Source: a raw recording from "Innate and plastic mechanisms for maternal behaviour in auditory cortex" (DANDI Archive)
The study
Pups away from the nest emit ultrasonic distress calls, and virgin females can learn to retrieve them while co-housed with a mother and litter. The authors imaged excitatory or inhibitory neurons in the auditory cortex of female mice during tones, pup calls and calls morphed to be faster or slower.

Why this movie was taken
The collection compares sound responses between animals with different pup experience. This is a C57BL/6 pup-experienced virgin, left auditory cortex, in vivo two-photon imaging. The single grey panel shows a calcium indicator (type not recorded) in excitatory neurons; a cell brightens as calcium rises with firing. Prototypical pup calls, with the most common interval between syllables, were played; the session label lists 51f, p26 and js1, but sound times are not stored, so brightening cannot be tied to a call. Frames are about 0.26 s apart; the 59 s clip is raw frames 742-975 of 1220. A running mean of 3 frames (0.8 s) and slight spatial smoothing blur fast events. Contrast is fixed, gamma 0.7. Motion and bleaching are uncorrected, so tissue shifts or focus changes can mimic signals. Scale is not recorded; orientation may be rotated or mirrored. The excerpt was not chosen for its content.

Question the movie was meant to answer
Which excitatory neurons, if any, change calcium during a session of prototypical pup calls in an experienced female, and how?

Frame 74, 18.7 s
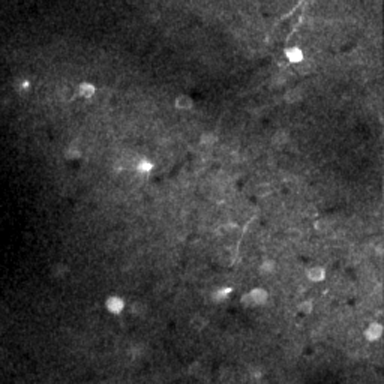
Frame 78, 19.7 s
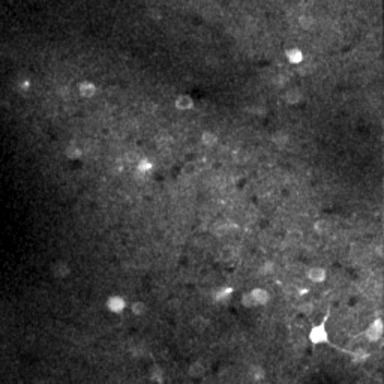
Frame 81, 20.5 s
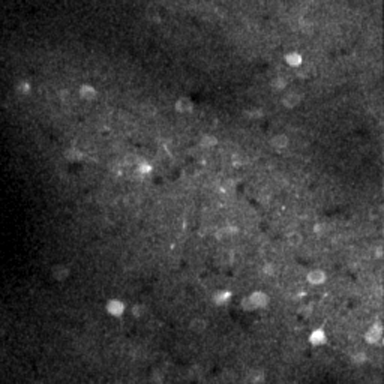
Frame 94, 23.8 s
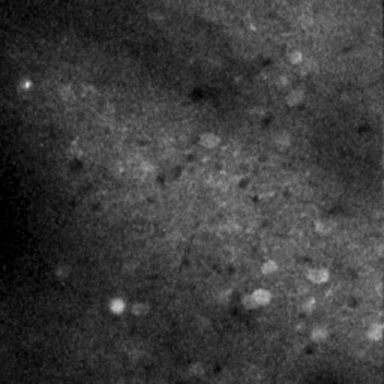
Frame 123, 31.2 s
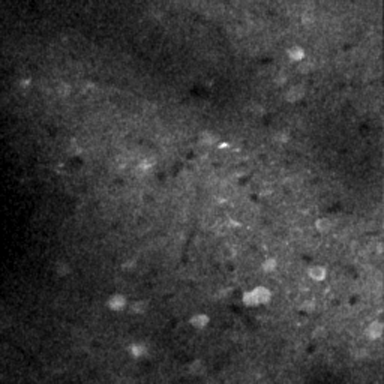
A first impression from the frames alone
Somata light as a ring first and look filled afterwards, suggesting a delayed nuclear calcium signal. Seen: the pyramidal-looking neuron is a ring at onset (19.2 and 32.0 s). It looks filled at 21.8, 23.6 and 33.8 s, when it is dim enough that display saturation should not hide a dark nucleus. The ring neuron is a ring at 10.0, 30.2 and 37.1-37.6 s, but filled and dull at 11.8, 31.2, 42.2 and 43.8 s. The soma near the round cell was also noted as ring, then filled, near 3.1-3.6 s. At similar brightness, the rising phase shows a dark nucleus and the falling phase does not. Known: in neurons nuclear calcium can lag and outlast cytoplasmic calcium, and some indicator enters the nucleus in strongly expressing cells. Inference: these cells carry some nuclear indicator and the nucleus loads late. The notes blamed saturation, which cannot explain the dim filled phase. The vessel-side neuron stays a ring throughout, so cells may differ. Blur, noise and plane shift remain alternatives.

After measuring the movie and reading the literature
Neuron centres brighten late and fade late
In most bright events measured in mouse auditory cortex, the outer part of a neuron's cell body brightens first and the centre, where the nucleus probably lies, brightens and dims a fraction of a second later, so some cells change from rings to filled discs.

A neuron's calcium signal need not rise everywhere in the cell body at once. Two tests that the nuclear reading needs could not be run: no nuclear marker and no compartment-specific indicator were imaged, and only a three-frame running mean was available. The cause therefore stays untested.

The sight itself is real. In linear intensity, with clipped pixels left out, the ring neuron's centre had 0.68 of the rim's rise at frame 37 and 1.24 at frame 42, at nearly equal rim brightness (1,670 and 1,693 units). Difference images show a dark disc at onset that fills. The pyramidal-looking neuron goes from 0.62 to 1.68 between frames 20 and 23, drops to 0.84 at frame 26 on brightening again, and refills to 1.46 by frame 29. The supposed steady ring beside the vessel also fills partly, 0.40 to 0.73, so the suggested cell difference fails.

Across six movies and four mice, the centre lagged in 78 of 85 bright events and 54 of 59 cells. The main movie and EV52 are clear (16/16 and 34/34 events), EV84 has few cells (8/8), the naive mouse is weaker (11/15), and the EV23 tone movie does not show it clearly (4/7). Without the noise cut, chosen after a first pass, it is 155 of 197.

Could processing make it? With one shared time course and real noise, simulation gave 46% positive and a median of zero. A compressive but undelayed core behind the running mean made a small false loop; 60 of 85 real events exceed its 95th percentile and 25 do not. Clipping is not needed (46/51 never-clipped events). Focus is not a full account: overall similarity barely changes and does not correlate with the loop, though a steady soma drifted the same way in three windows. The excerpt was not chosen for content.

The delay is short, about 0.2 s in 51 unclipped events, below the frame step. Calcium entering and leaving the nucleus late is the best account, but a general surface-to-centre delay or altered indicator behaviour in the nucleus remains possible, and the lag maps are only modestly centred. Nothing ties the lag to pup calls or experience.

The nearest paper opened, PMC9795003, saw nuclear calcium rise last in cultured hippocampal neurons; PMC1950097 saw no measurable barrier. What remains new is seeing that order within cells in living cortex. The source paper could not be opened. I rate this a modest new case of a known effect, and a caution that whole-soma traces can mix two time courses.

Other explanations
1) General surface-to-centre delay in the cell body, or late release around the nucleus, not nuclear calcium: about 13%. The disc-like onset hole argues against it, but depth blur and the weak lag maps leave it open.
2) Indicator in the nucleus behaving differently (binding, buffering, kinetics) without delayed free calcium: about 6%; not separable here.
3) Averaging plus a compressive core response: about 3% as a full account. Simulated, it makes a small false loop; 60/85 events exceed its 95th percentile, 25/85 do not.
4) Focus or plane shift: about 2% as a full account. Whole-field similarity differs by at most 0.04 between rise and fall windows, but dips to 0.73-0.75 at f47-49, so those frames are not relied on. Steady soma S does move with the effect in three windows (1.08 to 1.27, 1.21 to 1.54, 1.33 to 1.59; its sd is 0.25), is flat in f36-46 (1.41 to 1.38), and moves oppositely at f22-27. Steady soma T rises in f63-80 (1.21 to 1.47) and f118-127 (1.36 to 1.56). The loop does not correlate with change in focus similarity (Spearman -0.09, p=0.43).
5) Clipping or display gamma: about 1%; never-clipped events 46/51 positive.

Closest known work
NEAREST: PMC9795003 (passages opened): cultured hippocampal neurons, Fura-2, field stimulation; calcium rises first in dendrites, then under the membrane, centre, and last in the nucleus, with nuclear flux peaking at about 0.6 s against 0.2 s. Same order and sub-second scale; differs in culture, dye and imposed stimulation. Left as new: only the same order seen within cells in living auditory cortex, with the loop counted over six movies.
PMC1950097 (passages opened): cultured hippocampal neurons; nuclear and cytoplasmic transients virtually synchronous at 0.6 Hz imaging during firing, no delay at 11.6 Hz after uncaging. Speaks against a measurable nuclear barrier.
PMC9699699 (passages opened): cortex in vivo and in culture; nucleus-filled GCaMP cells have wider, slower transients than nucleus-excluded cells. Compares cells, not compartments through one event.
PMC8387235 (passages opened): maternal-behaviour study with GCaMP6s fibre photometry in auditory cortex; no subcellular data.
PMC2262942 (opened, no matching passage). PMC3777791 and PMC2858873, recalled from memory, were not available.

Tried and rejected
The noise cut of 12 was chosen after a first pass in which the two other EV23 movies were near chance (25/46, 22/39). Reanalysed at all cuts: 155/197, 117/134, 100/111, 78/85 and 52/54 positive at cuts 0, 6, 8, 12 and 20. The first vessel-side mask caught the dark vessel and was discarded, then redone from onset frames. Long fitted lags (1.9-5.9 s) for cell (115,305) were set aside because of later firing and clipping, and 5.9 s for cell (88,90) because the fit barely improved (SSE ratio 0.93). The ring-neuron crop in a check was cut off at its top and replaced by difference images. The reader's claim that the vessel-side cell stays a ring throughout was rejected.

